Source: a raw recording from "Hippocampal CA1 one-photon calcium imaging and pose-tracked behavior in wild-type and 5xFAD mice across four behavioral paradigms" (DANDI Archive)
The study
The collection covers wild-type and 5xFAD (Alzheimer's model) mice in open-field and contextual fear tasks, some given saline or MK-801. It was made for asking how CA1 cells represent place, movement, objects and context across days, genotypes and treatments.

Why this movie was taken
It is one routine recording of many, not chosen for its content. Wild-type female H39, 8 months old, freely explores a 44 x 44 cm arena with four fixed objects, day 3 of 4. Dorsal CA1 is imaged through a GRIN lens; GCaMP6s brightens as calcium rises in active neurons. Left: fluorescence, fixed contrast. Right: local dF/F above each pixel's 30th percentile, diffuse background removed, black 0 to white +51%; field-wide changes show only on the left. The clip lasts 59.43 s, starting 1 s into the session: 178 frames, each averaging 10 raw frames (about 0.34 s), so fast events are blurred. Pixels 2.53 µm. Rigid motion correction (largest shift 3.0 px); bleaching uncorrected; compression leaves blocky texture. The animal is not shown. Scored behaviour: speed 1-5 cm/s until about 20 s, mostly 0-2 until 52 s, then 4-5; at object 3 at 0.0-0.7 and 2.2-2.9 s, object 1 at 57.8-58.3 s; by the wall 19.5-50.3 s.

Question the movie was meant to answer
Which CA1 cells show calcium changes during exploration, when and where in the field, and do these relate to movement, location or objects?

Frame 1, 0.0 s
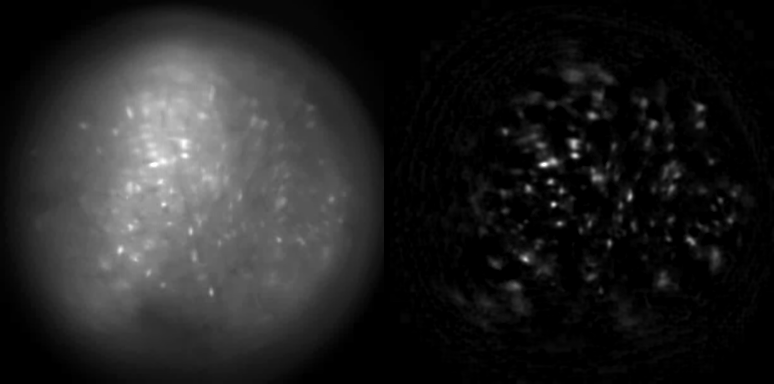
The system is dorsal CA1 in a freely exploring mouse: a thin sheet of tightly packed pyramidal cell bodies, with interneurons scattered among them, their dendrites running through the neuropil above and below. CA3 and entorhinal inputs drive the pyramidal cells, while local inhibition keeps most of them quiet at any moment. In other work, many fire in bursts when the animal occupies a particular place, and some also follow objects or speed. Spikes open voltage-gated calcium channels, and GCaMP6s reports the calcium that enters. Because the sensor decays over a second or more, it shows recent firing rather than individual spikes. The recording asks which cells become active as the mouse moves, meets objects and later stays near a wall.

The population is already active: dozens of soma-sized spots stand above their own baselines across the field, with several of the strongest close together in the brighter half. Softer patches are probably out-of-focus cells or neuropil, and early brightness may be slightly inflated by uncorrected bleaching. The mouse is scored at object 3 and moving slowly, but some of this calcium could remain from firing before the clip, so one frame cannot tie these cells to the object.

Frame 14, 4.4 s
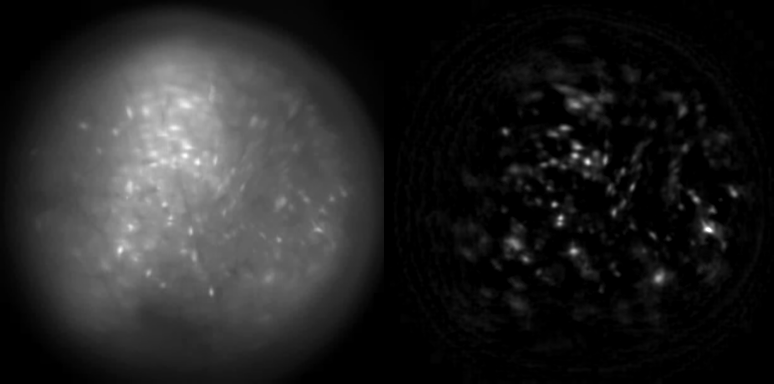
The active ensemble is turning over: some cells' calcium decays while others begin firing, so CA1 activity passes from one sparse subset to another within seconds. The strongest initial cells in the brighter half fade gradually. In the middle of the field, three neighbours come on one after another: the first rises at 0.7-1.0 s, the second at 1.3-1.7 s and the third at 1.7-2.0 s. All three then dim, two of them to about half or less by 4.4 s and the first more slowly. Fast onset and slow decay fit brief spike bursts, with calcium clearance and GCaMP6s unbinding outlasting the firing. By 4.4 s a new cluster is active in the brighter half, along with separate cells toward the opposite edge.

The first of the trio starts just as the first scored contact with object 3 ends, while the other two start later and all three are up before or as the second begins at 2.2 s. This one-second stagger argues against a shared simple contact response, though the first cell alone could follow the contact. Changing position, approach or heading could drive the sequence, but one pass cannot separate these. Thin oblique streaks at 4.4 s may be active processes, though a slight focus shift could also reveal them.

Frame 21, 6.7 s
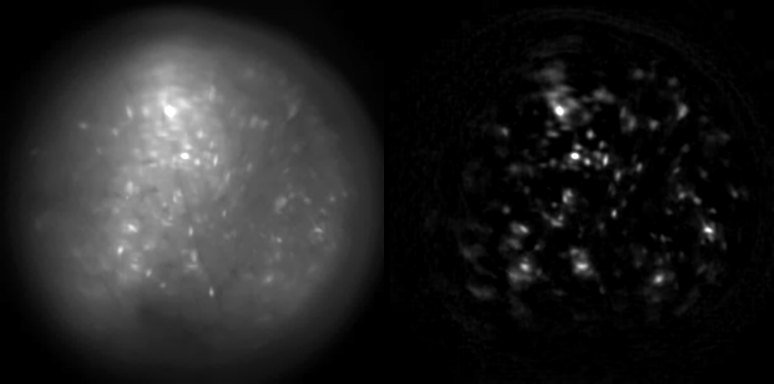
CA1 keeps recruiting cells one after another, and even close neighbours fire at different times. In the central cluster of the brighter half, one cell peaks around 4.7 s and then fades. The cell beside it climbs from 4.7 s, overtakes it by 5.4 s and stays bright through 6.7 s, probably because of repeated spiking. Farther out in the same half, another cell comes on strongly by 6.0 s and is among the brightest by 6.7 s. It also stands out in the raw fluorescence, with surrounding haze that is probably scattered light or out-of-focus cells and dendrites. Two broader patches toward the opposite edge switch on about a second apart, one at 5.4-5.7 s and one at 6.4-6.7 s. Each steps up as abruptly as the compact cells, so they are probably bursts in slightly defocused cells rather than slow neuropil signals.

No object contact is scored here, so contact cannot explain these onsets. The mouse averages only 1-2 cm/s and covers about 3 cm while passing from the wall into a corner, so place tuning is plausible but untested, and it would have to act over a very short path.

The oblique streaks weaken while compact spots along them persist, so some may have been rows of cells rather than processes; a focus shift remains possible.

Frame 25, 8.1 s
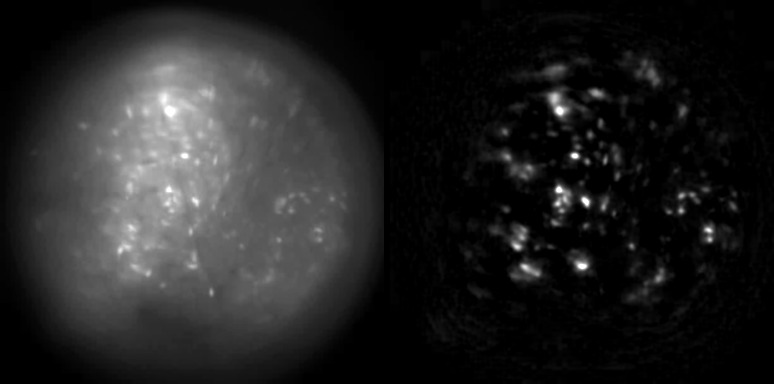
CA1 now recruits many cells within about a second: the area showing strong local signal roughly doubles between 6.7 and 8.1 s, with gains in several parts of the field. The clearest is a local group near the middle. One compact cell starts to rise at 7.1 s and is strong by 7.4 s. Just beside it, where there was one soft patch, several separate soma-sized spots brighten between 7.4 and 8.1 s. They also appear in the raw fluorescence, and their staggered rise favours several cells firing over scatter from one source. Shared excitatory drive or a brief drop in local inhibition could bring them on together. In freely moving mice, neighbouring CA1 place cells have firing fields no more similar than distant ones (PMC12933062), so chance is possible too.

A looser group in the dimmer half also strengthens, while a patch nearer the edge loses its bright core and spreads into haze. The two leading cells of the brighter half stay high, suggesting continued firing on top of slow sensor decay.

The diffuse raw fluorescence barely changes, so the extra signal belongs to resolved cells rather than a field-wide rise. The mouse moves at about 2 cm/s in a corner with no object contact, so contact and speed are poor explanations; position and heading remain open.

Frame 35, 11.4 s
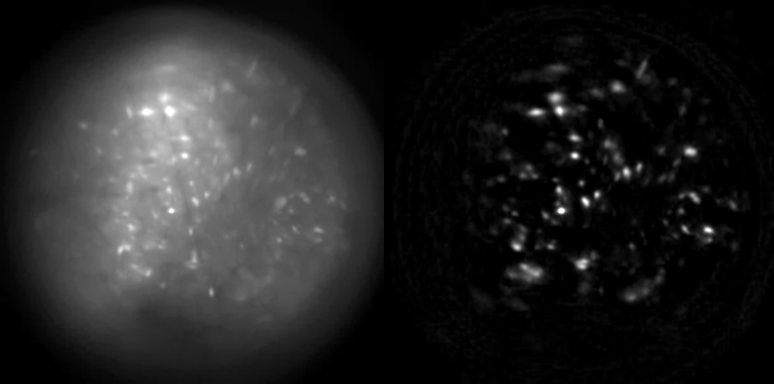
CA1 continues to hand activity from cell to cell. The recently recruited local group breaks up: its members decline at different rates, while one cell at its edge, which joined last at 8.1-8.4 s, is at full strength by 8.7 s and remains the brightest there through 11.4 s. It starts within a second of the others but fires far longer, which is compatible with a shared trigger followed by separate input to each cell.

Onset speed also differs. This edge cell, and another at the border between the brighter and dimmer halves, rise within about 0.6 s, which fits a burst. A cell beside the bright pair in the brighter half instead climbs steadily from about 8.7 to 11.1 s, probably because spiking repeats and calcium accumulates. An isolated cell in the dimmer half comes on at 10.4-10.7 s, as does a cell next to the long-active central compact cell, which itself only begins to dim at 11.4 s.

A thin streak near the far edge sharpens from haze and persists, possibly an active dendrite or a small focus change. With no object contact scored and the mouse moving at 2-3 cm/s along the wall and corner, changing position or heading remains plausible, but this single pass cannot test it.

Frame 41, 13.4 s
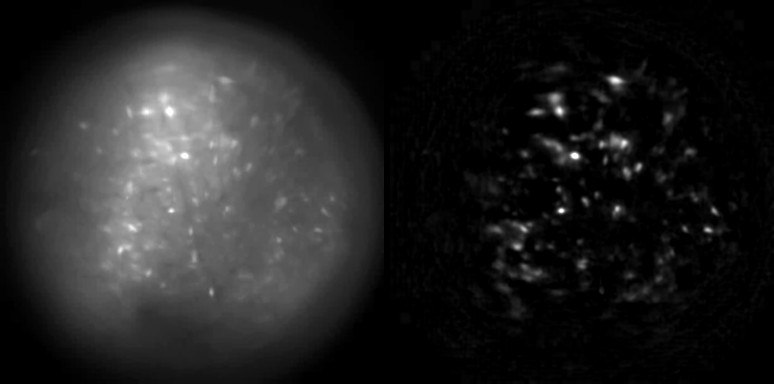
CA1 replaces part of its active ensemble while a few cells stay active. The isolated cell that came on in the dimmer half at 10.7 s fades over about two seconds, as expected after a short burst once calcium is cleared and GCaMP6s unbinds. Cells and a broad patch on the opposite side of the field also decline, and so does the long-active central compact cell.

Meanwhile, a cell near the centre appears by 12.1-12.4 s, is fully up by 12.8 s and holds through 13.4 s. At the border between the halves, a diffuse patch builds from about 12.1 s into a strong cluster by 13.1 s, visible in the raw fluorescence too. A soft cell farther out sharpens and brightens by 13.4 s. The compact cell in the brighter half had dipped by 10.7 s and climbs back to full strength by 12.1 s, so a second bout of spiking, not slow decay, keeps it bright.

Elongated haze grows beside that cell, perhaps active dendrites or deeper cells. A focus shift could contribute, but the persistent cells stay sharp. The mouse is in a corner at about 2 cm/s and no object contact is scored, so contact cannot explain this turnover.

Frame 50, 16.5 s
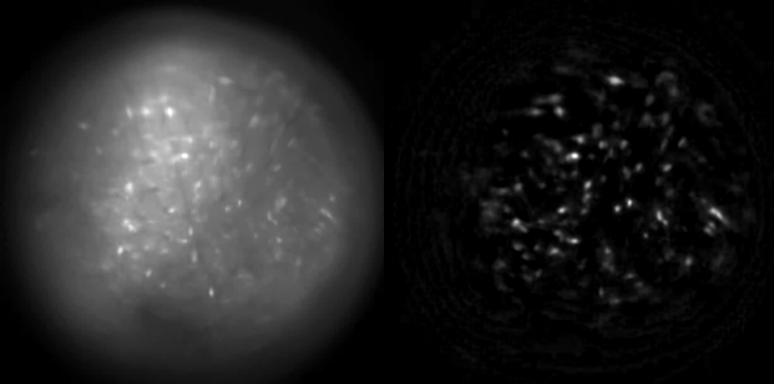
CA1 swaps one active subset for another while the whole field brightens as the mouse speeds up along the wall. The cluster at the border between the halves declines steadily from 13.4 s to well under half by 16.5 s, as expected when firing stops and calcium clears. The compact cell of the brighter half stays near full strength until 16.1 s, so it probably still spikes.

From 15.4 s a short row of cells brightens near the middle of the field. By 15.8 s a new cell switches on right beside the central cell that came on near 12.5 s and outshines it, a burst-like onset next to a fading neighbour. Another central cell sharpens, and an elongated pair joins in the dimmer half by 16.5 s.

At the same time diffuse fluorescence over the field climbs by about 9%, from 14.8 to 16.8 s, as speed rises from 2 to 4-5 cm/s. Calcium entering many dendrites, axons and out-of-focus cells probably adds up to this glow, though blood-flow or optical changes cannot be excluded. Many weaker spots, streaks and rings appear in the dimmer half then. The dark vessel-like lines do not sharpen and stable landmarks keep their width, so a focus shift is not needed to explain them. No object contact is scored.

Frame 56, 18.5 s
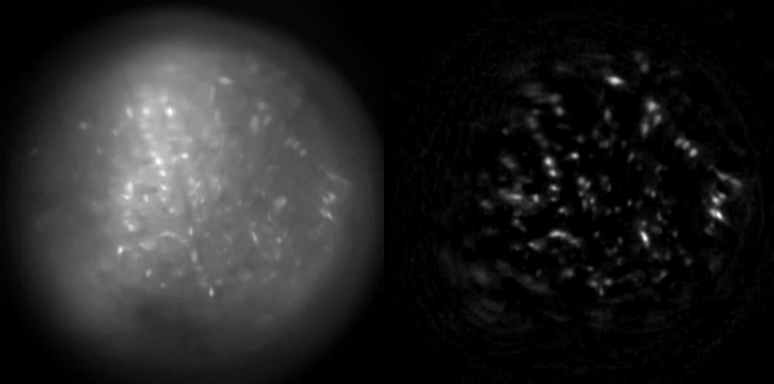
CA1 goes through a broad wave of recruitment as the mouse runs at up to about 5 cm/s along the wall and then turns into the centre of the arena at 18.0 s. About seventeen separate sources switch on within roughly a second around 17.8 s, scattered over the field; randomly shifting the cells' timings rarely gives more than fourteen. The diffuse glow is at its local peak at 16.8-17.5 s. Movement-related or turn-related excitation could drive both, but this is a single episode.

The central pair active at 16.5 s dims steadily, the newer member to about a third by 18.5 s, and the long-active compact cell of the brighter half dims too, as expected once firing stops or slows and calcium is cleared. In the dimmer half, an elongated cell appears by 18.1 s and strengthens by 18.5 s, an abrupt onset that fits a burst. In the brighter half, a chain of soma-sized spots lights up progressively from 17.5 s, while short segments nearby merge into a curved band, perhaps a dendrite, an axon or merged cells. A row near the far edge resolves into about three spots.

Stable landmarks neither widen nor move by more than about a micron here, so tissue movement is a weak explanation, although changes in deeper, unresolved tissue remain possible. No object is being touched.

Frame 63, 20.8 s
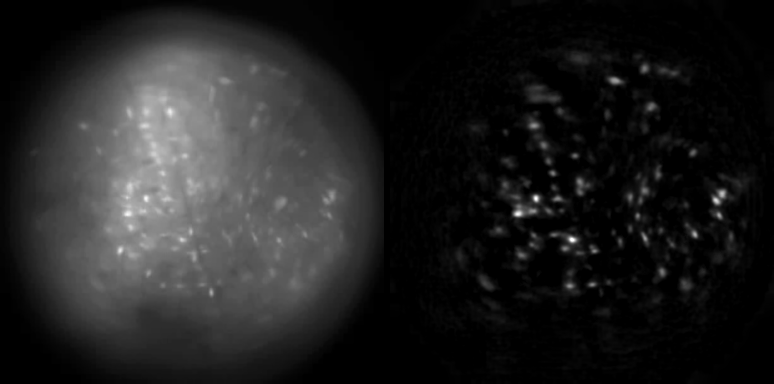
CA1 again replaces part of its active ensemble as the mouse crosses the centre, returns to the wall at 19.5 s and slows from 3 to 1 cm/s. Individual cells stay active, but the diffuse glow of the field falls by about 5%, so summed background activity probably drops with movement. In the brighter half, two neighbouring cells strengthen between 18.5 and 19.5 s and stay high through 20.8 s, probably through repeated spiking. They rise while the mouse is still in the centre zone, so approach or position could contribute, but being scored at the wall cannot have triggered them. Meanwhile, the elongated cell in the dimmer half declines to little over half, as expected after a burst. In the three-cell row near the edge, one cell fades, another strengthens and the third holds before slipping, so these close neighbours again differ.

A compact cell at one end of the curved band brightens abruptly by 20.8 s, while the band itself weakens. This sets it apart from the band's earlier signal and favours a separate burst. The chain's original bright members dim as softer spots farther along it emerge, fitting staggered recruitment. Beaded rows and oblique streaks also appear elsewhere; since stable landmarks barely move, a focus shift may add to these but is not clearly shown.

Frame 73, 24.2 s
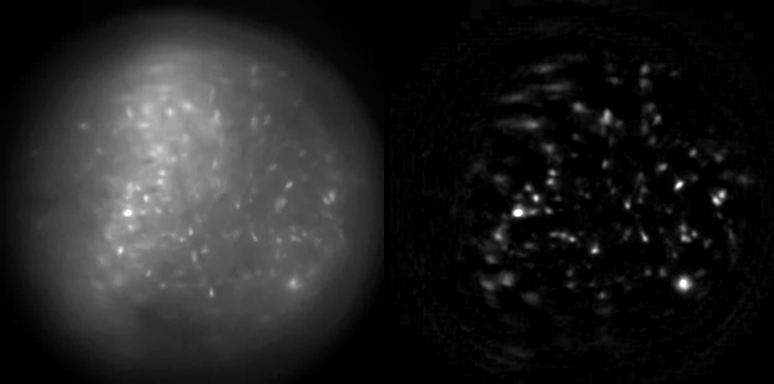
CA1 keeps a small active ensemble while the mouse is nearly still by the wall, and new cells join without any new object contact. In the brighter half, the outer cell of the pair that strengthened near wall entry climbs further from 21.5 s, is very bright by 22.5 s and stays so, while its partner starts to dim by 24.2 s. Sustained spiking in one and slowing in the other would explain the split.

Near the far edge of the dimmer half, a cell steps up at 21.2-21.5 s. Close by, a broad, round source builds from a faint patch at 20.8 s to full strength by 22.5 s and holds; it shows in the raw fluorescence too. The gradual rise suggests repeated firing, and its halo suggests a slightly defocused soma. A separate elongated cell goes from nothing to strong at 23.5 s and peaks by 23.8 s, more like a burst. The burst at the end of the curved band stays high until about 22.2 s and then falls by nearly half by 24.2 s.

The chain's outer members give way to smeared streaks. Stable landmarks there stay as sharp as before and shift by little over a micron, so small tissue movement may contribute, but defocused deeper cells or processes are equally possible.

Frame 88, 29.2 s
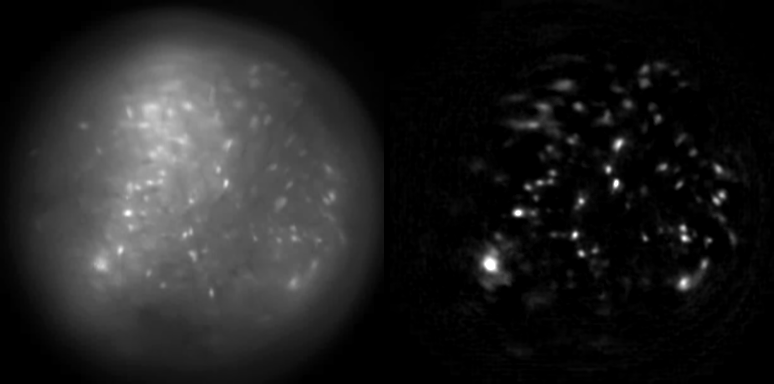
CA1 keeps handing activity between cells although the mouse barely moves and stays by the wall, so this turnover needs neither much travel nor object contact. The diffuse glow of the field is now about a tenth below its level in the first seconds, while resolved cells remain as active as before. Beside the long-active cell of the brighter half, a short row of cells brightens together by 25.9 s and then fades gradually, as expected after a brief episode of firing. A compact cell at the border between the halves appears by 26.5-26.9 s, reaches the display ceiling by 27.2 s and stays there. A small central group comes on in staggered order between 26.5 and 28.9 s; its first member is already dimming while its last is still bright at 29.2 s.

Near the edge of the brighter half, a diffuse patch grows from about 25.5 s into the strongest source by 27.9 s, also visible in the raw fluorescence. Its halo suggests a defocused cell, probably spiking repeatedly. The round source across the field declines slightly.

By 28.9 s two spots join beside the border cell, but distant streaks change too, so tissue movement may contribute. In other work, still mice show ripple-linked reactivation; these 0.34 s averages cannot separate that from heading- or place-driven firing.

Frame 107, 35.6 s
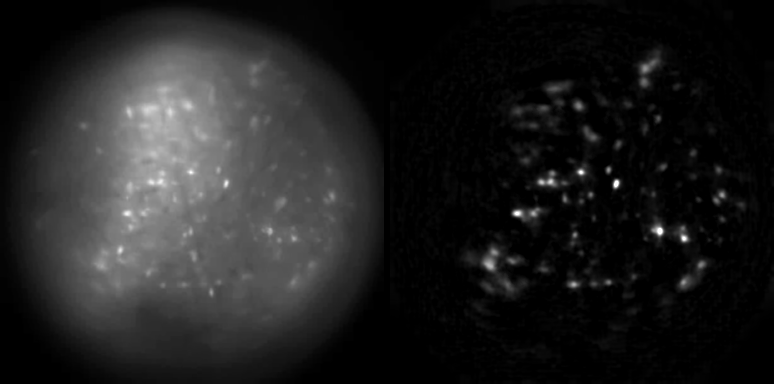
CA1 first settles into a slowly changing ensemble while the mouse stays by the wall, then recruits a new subset near 35 s without any scored object contact. Among the three border spots, one cell holds at the top of the display range throughout, while its larger neighbour loses about two thirds of its signal and the third flickers up and down, so adjacent cells again follow separate firing histories. The long-active cell of the brighter half also persists, probably through repeated spikes. The large diffuse source near that half's edge stays near maximum until about 31.5 s and then loses about a third by 35.6 s, slower than the decays seen after brief bursts here, so its firing probably tapers rather than stopping at once.

Between 34.6 and 35.6 s, a compact cell in the dimmer half rises from a modest spot to one of the strongest sources, fitting a burst. A central cell joins at 35.3 s, and a low row begun by 33.9-34.6 s extends. Patches near opposite edges change shape together; stable landmarks hold still, so movement of the whole tissue is unlikely, but deeper structures cannot be resolved. With speeds of 0-1 cm/s, distance moved poorly explains the recruitment; heading or internally generated activity remains possible.

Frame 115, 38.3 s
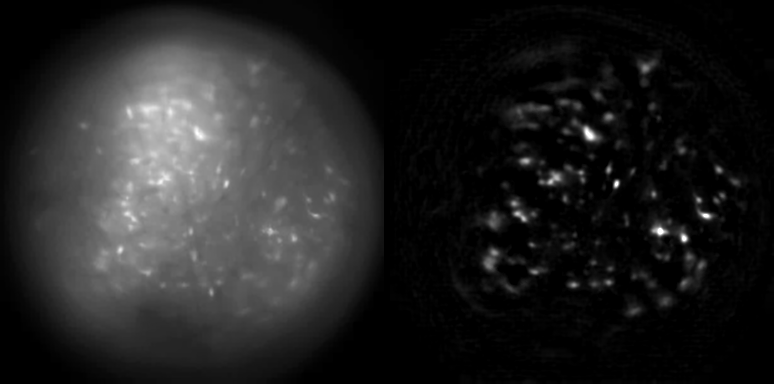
CA1 adds new active cells in two steps while the mouse stays nearly still by the wall. In the brighter half, an elongated source strengthens by 35.9-36.3 s, slips back by 37.3 s, then climbs again by 37.9 s to become one of the strongest, in the raw fluorescence too. This double rise suggests a second bout of spiking before the first calcium load clears. A neighbour on that side appears by 35.9-36.6 s and holds, while a compact central cell falls to half over about two seconds.

The compact cell that rose in the dimmer half at 35 s is still strong, so it probably kept firing rather than giving one brief burst. The border cell also persists.

At 37.9-38.3 s, a curved source near the dimmer half's edge and a patch among the central row brighten abruptly together, and ring-like outlines and thin processes emerge. The diffuse glow rises by about 6% over this interval although the mouse moves at only 1-2 cm/s, so it does not simply follow speed; summed neuropil activity is a likely source, with blood flow or optical changes possible. Stable landmarks keep their width and place, so shared excitation is at least as likely as a focus shift. No object contact is scored.

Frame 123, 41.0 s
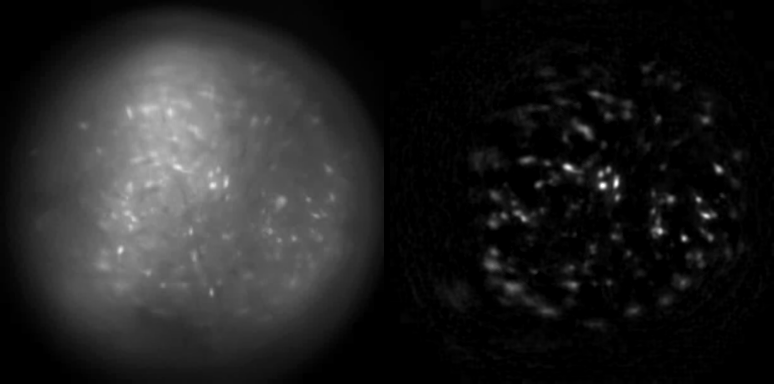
CA1 shifts activity into a tight group at the border between the halves while the mouse stays nearly still by the wall. The persistent border cell remains bright and unchanged to 40.6 s. Then, between 40.3 and 41.0 s, at least three more soma-sized spots switch on beside it, one becoming about as bright as the border cell; they show in the raw fluorescence too. Their separate outlines and staggered onsets favour several cells bursting over scatter from one source, through shared excitation, local disinhibition or coincidence. An elongated source farther into the brighter half also appears by 40.3-40.6 s.

Meanwhile, the source that climbed in two steps fades to about half over some two seconds, so its second bout has probably ended. The strong pair in the dimmer half dims later, mainly after 40.0 s.

The diffuse glow stays raised, about 8% above its level at 35 s, although the mouse moves at only about 1 cm/s. Broad patches near the edge and a vertical row in the dimmer half emerge during this time. Stable landmarks stay in place and in focus, so these may be active cells, though a shift in deeper tissue cannot be excluded. No object contact is scored, but heading and internally generated activity remain possible.

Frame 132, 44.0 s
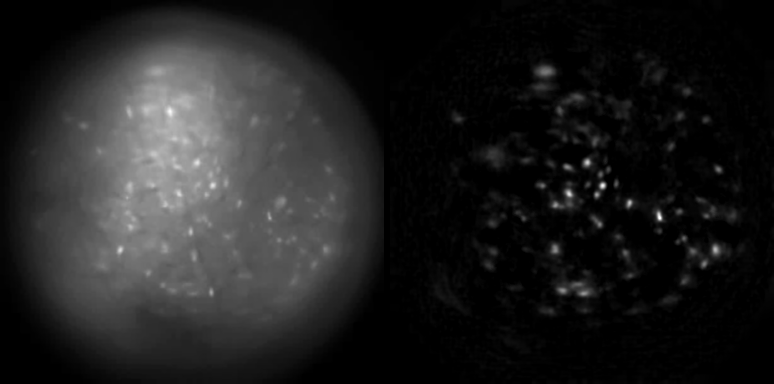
CA1 breaks up the tight border group and adds new cells around it, while the mouse stays nearly still by the wall. The border cell that had been bright since about 27 s loses most of its signal, from 41.0 to 44.0 s, so its long bout of firing has probably ended. The neighbour that switched on beside it at 40.6-41.0 s takes over and stays near the display ceiling until about 43.3 s. A compact cell just farther into the brighter half switches on by 41.6 s, matches that neighbour through about 43.0 s and then slips by only about a third, so it probably kept spiking for a second or two rather than giving one brief burst. Another cell joins the group at 42.6 s. These different histories argue against one shared drive sustaining the group.

In the dimmer half, one cell within the vertical row brightens by 42.0 s and stays strong as the rest fade, so at least part of that row was real firing. Between it and the border, a cell that had fired near 16 s switches on again only at 44.0 s.

A central cluster builds from 42.6 s, as do patches near opposite edges, without any blur or displacement of stable landmarks. The diffuse glow falls back by about 5%. No object contact is scored.

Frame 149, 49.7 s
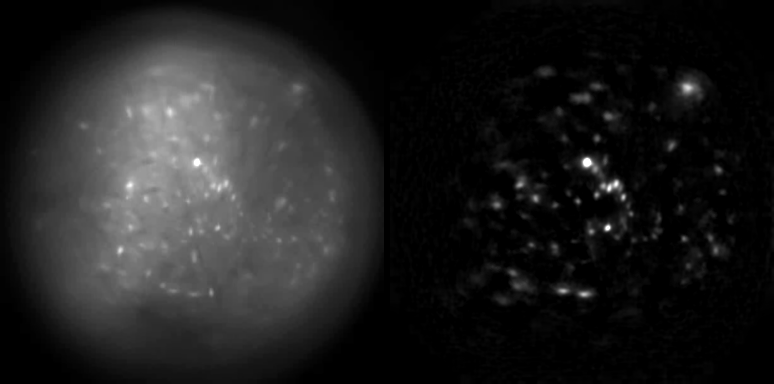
CA1 concentrates strong activity in a few cells while the mouse stays nearly still by the wall. Just inside the brighter half from the border, the compact cell that fired near 41.6 s jumps again between 45.0 and 46.0 s to become the brightest source and stays there through 49.7 s. That plateau outlasts the earlier bout, so repeated spiking probably sustains it. A neighbour already bright at 45.0 s fades, fires again at about 47 s and fades once more, while a cell in the dimmer half peaks around 46 s and declines. Several border cells form a separately resolved row from 45.0 s and persist, but change in relative strength: the border cell active earlier, silent since about 44 s, returns at 48-48.5 s.

By 49.7 s, a compact cell beyond that row has switched on within about a second, fitting a burst. Near the dimmer half's edge, a faint patch becomes a strong, haloed source, probably a defocused cell; both appear in the raw fluorescence. In the brighter half, a pair of neighbours just begins to rise at 49.4-49.7 s, before the mouse leaves the wall. Fine spots extend the border row and may be further cells or a small focus change. No object contact is scored.

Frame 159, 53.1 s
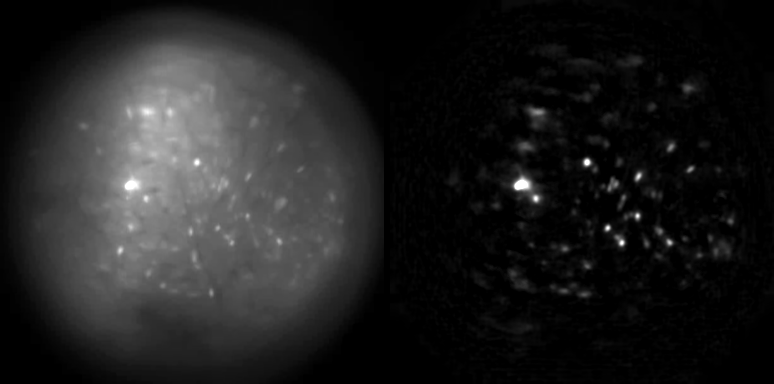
CA1 moves its strongest activity to a pair of cells in the brighter half just before the mouse leaves the wall for the centre zone at 50.3 s. The outer one starts at 49.4-49.7 s and the partner at 49.7 s, while the animal is still scored at the wall and nearly still, and both are strong by 50.4 s. Neither wall exit nor faster movement can therefore have started them; heading, an approaching turn or movement preparation could. The outer cell's raw signal is already at its plateau by 50.0-50.4 s and stays there, probably through continued spiking. Its later widening, to 52.7 s, is on one side and so probably reflects a close neighbour joining, although display saturation adds to it.

The haloed source near the dimmer half's edge falls to less than half by 52.0 s, consistent with reduced firing and calcium clearance. The previous leading cell stays bright.

At 51.7-53.1 s, compact spots appear in turn near the border and oblique sources in the dimmer half, while the border row breaks into streaks, as speed rises to about 4 cm/s. Dark vessel-like lines do not sharpen and stable landmarks keep their width, so much of this is probably recruitment with movement. The diffuse glow has not yet risen.

